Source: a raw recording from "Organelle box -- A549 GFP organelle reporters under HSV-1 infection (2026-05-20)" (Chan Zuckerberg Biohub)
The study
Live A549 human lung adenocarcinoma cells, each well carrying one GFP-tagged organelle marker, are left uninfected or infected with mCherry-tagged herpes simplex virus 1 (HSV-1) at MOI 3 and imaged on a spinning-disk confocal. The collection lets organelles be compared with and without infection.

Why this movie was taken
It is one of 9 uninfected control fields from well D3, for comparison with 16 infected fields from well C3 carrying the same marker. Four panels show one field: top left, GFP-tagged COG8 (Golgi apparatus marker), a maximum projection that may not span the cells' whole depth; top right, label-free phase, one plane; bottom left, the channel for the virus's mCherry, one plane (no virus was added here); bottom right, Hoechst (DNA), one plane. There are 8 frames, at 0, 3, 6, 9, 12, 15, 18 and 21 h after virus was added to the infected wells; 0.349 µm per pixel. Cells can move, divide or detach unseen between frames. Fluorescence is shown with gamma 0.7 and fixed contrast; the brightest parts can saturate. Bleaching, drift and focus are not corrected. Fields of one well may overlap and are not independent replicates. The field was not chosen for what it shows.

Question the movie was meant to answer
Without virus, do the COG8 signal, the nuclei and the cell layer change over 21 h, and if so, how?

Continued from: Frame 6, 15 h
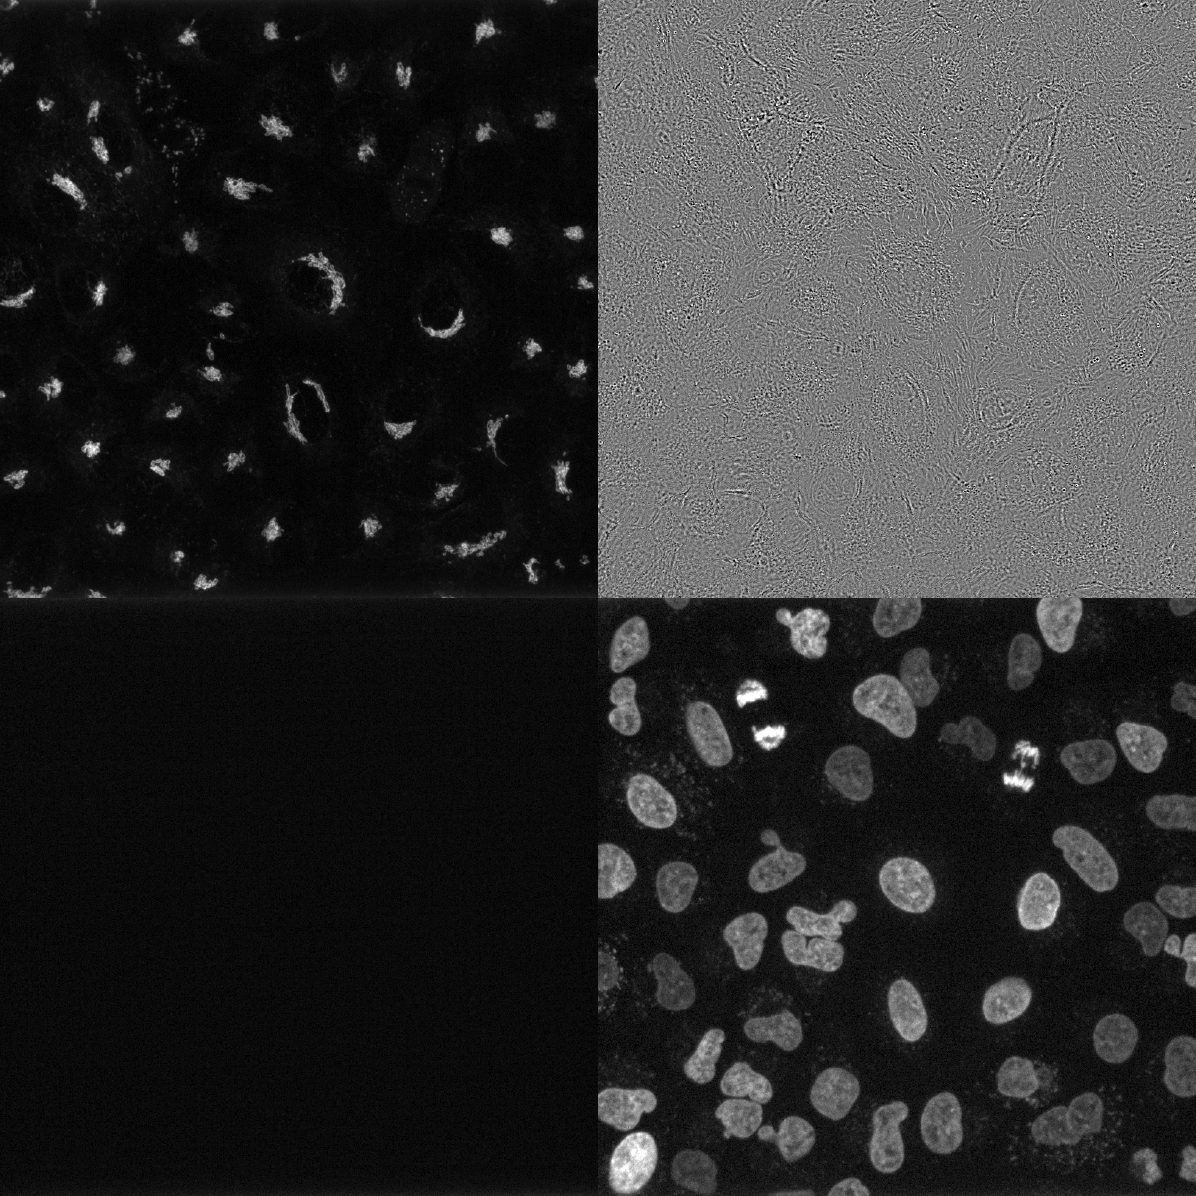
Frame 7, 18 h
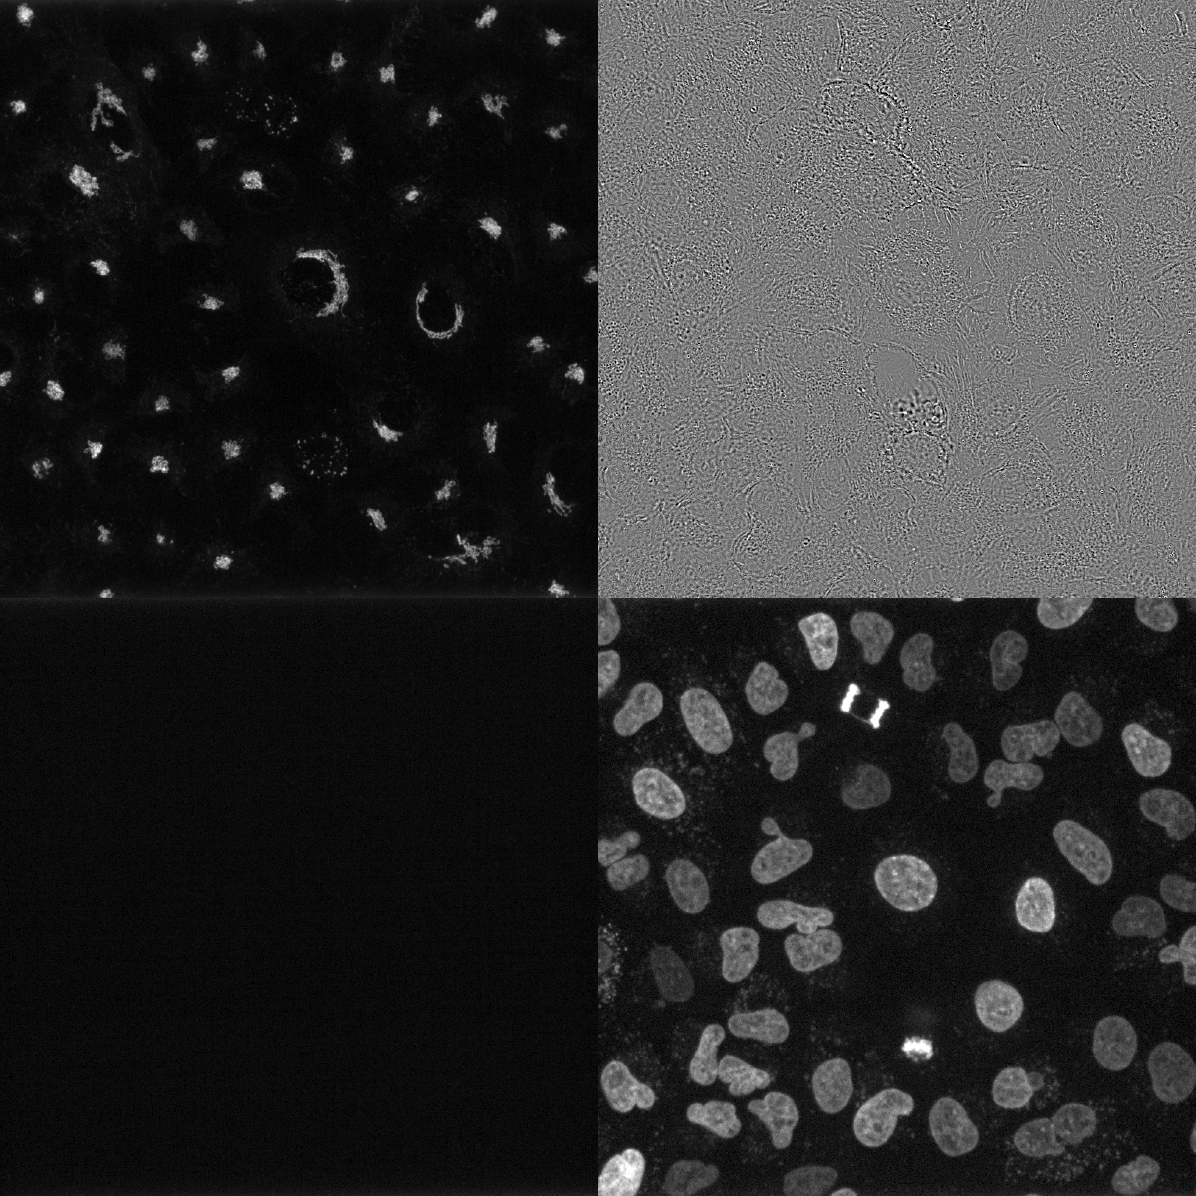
Two more cells have entered mitosis and dismantled their Golgi. Near the top centre, a cell that held a compact COG8 cluster is in anaphase, with a thin chromatin bridge still joining its separating chromosomes. The lower-loop cell has one dense, plate-like chromatin mass in focus, but a second rounded lobe lies beside it with a faint out-of-plane Hoechst glow, so it may already be separating its chromosomes; its rounding probably opened the small bare gap next to it. Both scatter COG8 as puncta. The top-centre chromosomes are only about 12 µm apart, similar to the 15 h cell whose COG8 was mostly haze, so cells probably differ in how fully they disperse. The lower loop's thinning may have preceded mitosis.

Both 15 h anaphase cells have produced paired nuclei, each beside a compact COG8 cluster, showing rebuilding within 3 h. One daughter in each pair carries a nuclear bud, perhaps from mis-segregated chromatin. A left-edge cell has probably divided too.

The tightly apposed sisters remain lobed although their Golgi has compacted, so Golgi regathering outpaces nuclear smoothing. In interphase, the central C persists around a nucleus whose area has grown from about 300 to 380 µm² since 12 h, while its neighbour's crescent has lengthened into a horseshoe. mCherry stays dark.

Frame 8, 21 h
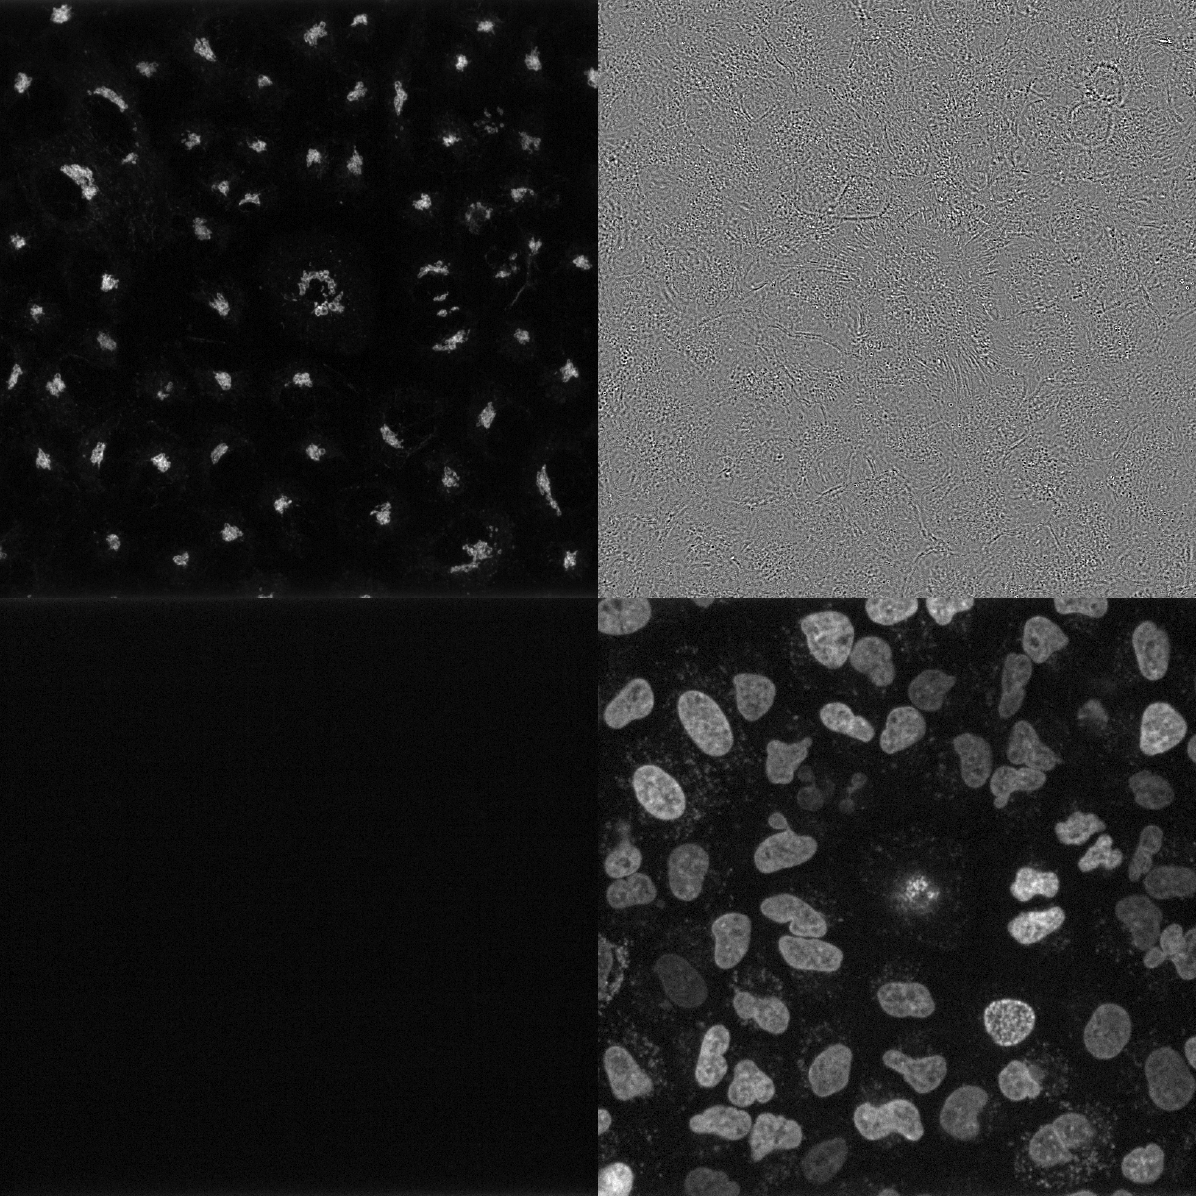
The cells continue to divide, from compact as well as opened ribbons. The horseshoe cell has produced two bright, lobed nuclei with COG8 patches on their outer sides and smaller pieces between them; in other work, telophase Golgi re-forms as a larger ribbon by the centrosome and a smaller one near the midbody [PMC4679863]. Just beside it, a cell whose COG8 was compact at 18 h has also become two lobed nuclei with ragged COG8. Near the upper right, a rounded doublet with hazy chromatin and COG8 fragments is probably late in mitosis.

The central cell's C has broken into fragments, and only a speckled cap and haze remain of its enlarged nucleus. It is probably entering mitosis, with most chromatin outside the Hoechst plane. Below it, a cell with newly speckled, prophase-like chromatin still has compact COG8. Opening is therefore neither required before mitosis nor followed by it every time.

Above centre, a dim nucleus has given way to two groups of small, separate nuclear bodies, each beside compact COG8, as after a division with mis-segregated chromosomes. Both 18 h mitotic cells have probably become paired nuclei with compact Golgi, without a visible bridge, and the small gap has closed.

Over 21 h, this uninfected layer grew denser, while Golgi loss stayed cell-by-cell and recovered after division. mCherry stayed dark.

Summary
These uninfected A549 cells cycled between a compact Golgi and one dismantled for division. Interphase cells kept COG8 in a perinuclear cluster or arc; in other work, dynein and microtubules maintain this ribbon. At 0 h the sheet had gaps, one telophase pair and two probable prophase cells, which by 3 h had apparently become four daughters.

Spreading and division closed the left gap by 9 h and the lower one by 12 h. The layer stayed dense, though a small gap accompanied mitotic rounding at 18 h and had closed by 21 h. Mitotic cells seen at 6, 12, 15 and 18 h showed COG8 as faint haze, puncta or fragments, consistent with ribbon breakdown at mitosis. Daughters regained compact clusters, within 3 h for the divisions seen at 12, 15 and 18 h.

Interphase ribbons also opened and regathered, as the central cell's did between 3 and 9 h before opening again. Many daughter nuclei began lobed; some smoothed, while others kept buds. At 21 h the central cell's C had fragmented, probably at mitotic entry.

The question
All three change without virus, largely along with growth and division. COG8 stays perinuclear in most cells at every time, with no field-wide dispersal; in an infected field it broke into scattered puncta, so dispersal would have been visible. COG8 disperses in single cells at mitosis (12, 15 and 18 h) and is compact in their probable daughters by the next frame. Segmented nuclei roughly double, from about 36 to 71, as in two other uninfected fields (about 41 to 82 and 90), although lobes and migration affect the count. Median nuclear area falls from about 260 to 190 µm², and many nuclei are lobed. Total COG8 signal falls by about a quarter, so the signal per nucleus falls by more than half. Some cells followed without division kept theirs, so sharing between daughters probably contributes; bleaching may too. The sheet fills its gaps (0 to 12 h) and becomes denser. mCherry stays at background.

The movie answers clearly that change occurs and what kind. It answers only partly on rates, because 3 h sampling hides most divisions, brightness is not corrected for bleaching or focus, and fields of one well are not independent.

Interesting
1. Wide Golgi loops preceded some divisions, but not reliably. Ring, lower-loop and horseshoe cells apparently divided (12 to 21 h), and the central C may be following. At least five cells divided from compact or short-band ribbons, and one loop regathered. Other work finds that the ribbon must be unlinked in G2 [PMC9263219]; opening could be a visible part of that. Nuclear enlargement alone does not explain it: the horseshoe cell's nuclear area shrank from about 370 to 260 µm² as its ribbon opened. Confidence in a link is low. A FUCCI reporter with 10-minute imaging would test this.

2. Nuclear lobes and buds outlasted Golgi reassembly, an anaphase bridge was visible at 18 h, and at 21 h one division left two groups of small separate nuclear bodies. Mis-segregation in this aneuploid line could explain them, as could Hoechst or light damage; a related dye, SiR-Hoechst, causes anaphase bridges under light [PMC10509460]. The persistence is fairly certain, the cause is not. Imaging histone-tagged cells with and without Hoechst and at lower light, plus lamin and centromere staining, would separate these.

3. Extranuclear Hoechst puncta rose about fourfold over 21 h, and also rose in two other uninfected fields. They are conspicuous around some nuclei, including an adjacent pair at lower right whose COG8 stayed broad throughout. They could be dye in lysosomes, mitochondrial DNA or mycoplasma. Their increase is fairly clear, though focus could contribute; their identity is unknown. LysoTracker, TFAM staining and mycoplasma PCR would help; a membrane marker would show whether the pair is one binucleate cell.

